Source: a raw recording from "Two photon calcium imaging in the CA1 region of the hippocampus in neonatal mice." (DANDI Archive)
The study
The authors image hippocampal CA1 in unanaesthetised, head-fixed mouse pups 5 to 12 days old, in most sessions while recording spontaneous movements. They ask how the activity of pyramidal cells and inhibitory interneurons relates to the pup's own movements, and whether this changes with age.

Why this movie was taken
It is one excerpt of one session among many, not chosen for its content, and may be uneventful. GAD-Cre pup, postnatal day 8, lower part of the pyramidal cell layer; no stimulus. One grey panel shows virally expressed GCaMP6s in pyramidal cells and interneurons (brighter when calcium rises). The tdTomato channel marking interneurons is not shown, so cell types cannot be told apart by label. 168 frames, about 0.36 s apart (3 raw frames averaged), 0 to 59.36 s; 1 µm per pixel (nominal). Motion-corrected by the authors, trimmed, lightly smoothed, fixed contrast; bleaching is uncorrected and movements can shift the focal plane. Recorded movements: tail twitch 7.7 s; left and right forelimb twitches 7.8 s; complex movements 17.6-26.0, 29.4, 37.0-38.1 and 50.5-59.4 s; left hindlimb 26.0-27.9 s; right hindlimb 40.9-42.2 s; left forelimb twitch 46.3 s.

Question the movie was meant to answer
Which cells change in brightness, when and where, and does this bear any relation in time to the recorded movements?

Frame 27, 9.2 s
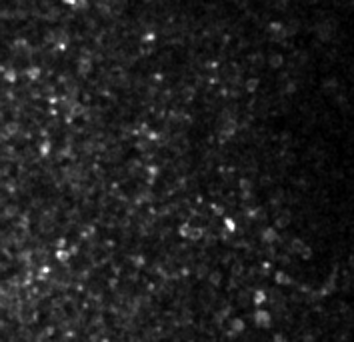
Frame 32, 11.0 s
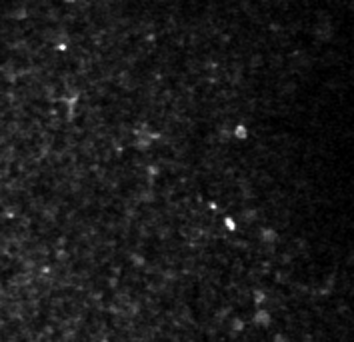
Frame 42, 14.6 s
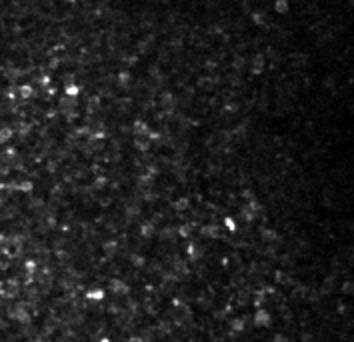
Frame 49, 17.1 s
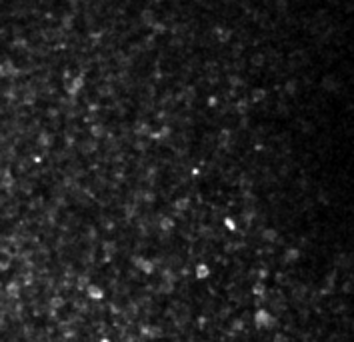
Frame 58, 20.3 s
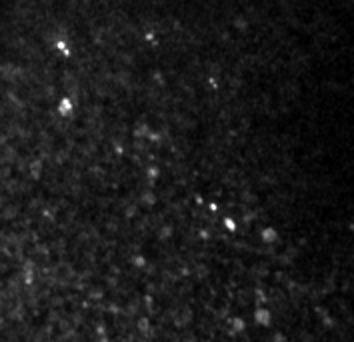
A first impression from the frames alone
One upper-left element turns on about a second after several movements and stays lit for seconds. Frames: this fixed spot is a faint dot or doublet at 0 to 8.2 s. It is bright at 9.2 to 11.7 s, faint at 13.5 to 17.1 s, bright from 18.5 to 32 s, weak at 33.8 to 35.5 s and bright again at 37.7 to 40.5 s. It is nearly lost at 43.4 to 46.2 s, then bright from 47.3 s to the end, doubling when the tissue moves. Four on-phases start about 0.7 to 1.5 s after the movements at 7.7, 17.6, 37.0 and 46.3 s. It rises at 17.6 s while the population collapses, and it ignores the right hindlimb movement. Knowledge: one short burst in GCaMP6s should not last 10 s or more, so repeated firing or sustained calcium would be needed. Inference: this could be a neurite of a cell held active by movement or the state after it. It could also be a static bright structure brought into focus when the pup moves and slowly drifting out. Either would be useful: a movement-state cell, or a built-in focus reporter.

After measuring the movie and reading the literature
Bright spot stays lit after some pup movements
In the hippocampus of one eight-day-old mouse pup, a small spot brightens within about a second of four of eight recorded movements and stays bright for seconds; calcium activity is the likelier cause, but my tests do not rule out a change of focus.

Untested first: no z-stack, red channel or sleep/wake record is available here, so neither the cause nor the cell type can be settled. My substitute test for focus came out weak and slightly against calcium.

Movement drives CA1 in young mouse pups. In this one-minute excerpt from a P8 pup, the first reader noticed a dot that seemed to switch on after movements and stay lit.

The brightening is real. After 4 of 8 recorded movements the dot crosses half its rise within 0.5 to 0.9 s. At three others it was already bright, and after the right hindlimb movement it fell. It is on in 19 of 27 frames 2-4 s after movement, 2 of 12 at 4-6 s and 0 of 14 later, from only two gaps. The movement link is modest: p=0.013 or 0.037 depending on the window, for a dot picked by eye, ranking 11th of 134 strong sites. Other sites brighten after movement too, so the dot is not unique. The population falls while it rises in only 2 of 4 cases.

Is it calcium or focus? For calcium: the dot keeps its place and width through three slow fades; the tissue pattern before and after each of the 4 on-switches matches as well as usual; and three motion episodes dim it. Against: on and off periods differ slightly in background (p=0.019), and their similarity overlaps that of visibly moving frames. Population activity also differs between these periods, so this cannot decide the matter. I put calcium at about 0.6 and focus at about a third.

Processing matters. Three raw frames are averaged into one, and during movement this doubles or streaks other spots in the same direction, so the doubling is largely an artefact. Averaging cannot make on-phases that last many frames. Clipping flattens the peaks, and the excerpt limits the test to eight movements. A soma-like body appears beside the dot in frames 153-163; that it is the same cell is my inference.

Long on-runs occur in 5 of 5 other movies, so persistence is ordinary. Persistence with at least three movement rises was found at 2 of 134 sites here and 0 of 695 in four other movies, which have fewer movements.

The source paper already reports activation after movement in both cell classes at P5-8. What remains as new is a seconds-long on-state at one spot in one pup. The full 12,500-frame session with its red channel would decide it.

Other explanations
Calcium and focus (items 1-2) are shares of the cause; items 3-5 are separate questions that can hold together with calcium.
1. Bright structure moved into focus by movement and drifting out: about 0.33. For: rises follow movements; a soma-like body appears during motion at 54-58 s; the epoch at 24-26 s resembles the motion frames (local r=0.84); on and off backgrounds differ slightly (p=0.019). Against: ordinary background match at 4 of 4 on-switches; motion episodes give dips.
2. In-plane displacement: about 0.05. Global residual shift is at most about 0.4 px, and the on-state outlasts motion; local non-rigid distortion was not measured.
3. Timing by chance or general slow activity: about 0.35. For: 4 of 8 movements, 11th of 134 sites, hand-picked, long on-runs in all other movies. Against: 0 of 14 frames on beyond 6 s after a movement, but these come from only two gaps.
4. Arousal or wake state after movement: not testable, no state record. Some rises follow twitches.
5. Pyramidal cell instead of interneuron: not testable without the red channel.
Staggered onset of the sites at x199-224, y200-237 (+0.49, +2.16, +2.70 s after 46.3 s) argues against a single axial shift for those sites, which are 15-45 px from one another. They lie about 200 px from the dot, so it says little about focus at the dot; my first version overused this.

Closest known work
PMC9363116 (opened in part), nearest: same dataset; CA1 interneurons, and pyramidal cells before P9, activate after movement. Left as new: only the seconds-long on-state of one spot, in one minute of one pup.
PMC6428725 (opened in part): adult CA1 oriens/alveus interneuron dendrites, spreading regenerative calcium during locomotion. Differs: adult, identified cells, running.
PMC7438055 (opened in part): same group's pup imaging; different cell types show different calcium dynamics in one field. Differs: method paper, no movement relation in the passages read.
PMC10808551 (abstract only): adult PV interneurons increase activity with running speed.
PMC10217913 (abstract only): neonatal rat, movements thought to trigger early sharp waves; no cell-level sustained calcium.

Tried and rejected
Went against the calcium reading, or failed to support it: background-pattern difference between on and off epochs (p=0.019) with ranges overlapping motion frames; switching pairs less alike than non-switching, 0.613 vs 0.661; dot correlates with similarity to the median image, r=0.62 in still frames, confounded by population activity; tissue above the dot slightly brighter when on (116 vs 100, r=0.32), left r=0.19, right -0.09, below -0.46, not specific enough to prove a soma.
Went against strong movement locking: fall after 40.9 s; p=0.037 with a square window; rank 11 of 134; 8 of 10 other listed sites not locked at p<0.05 or only marginal, one (x262 y318) falling after movement (one of ten below 0.05).
Withdrawn from the first version: second dot as real anatomy; '0 of 36 frames'; background test as clearing focus; neighbours' stagger as evidence about focus at the dot.
Uninformative: reference structure x230 y223 (r=0.25 but clipped, and far away); width fits when the dot is dim (many hit the 3.5 bound) and the first fade's position (x sd 1.46 px); decay times 1.1-3.7 s.
Dot against whole-field mean r=-0.32. No repeated frames. A check failed and was rerun as a check.

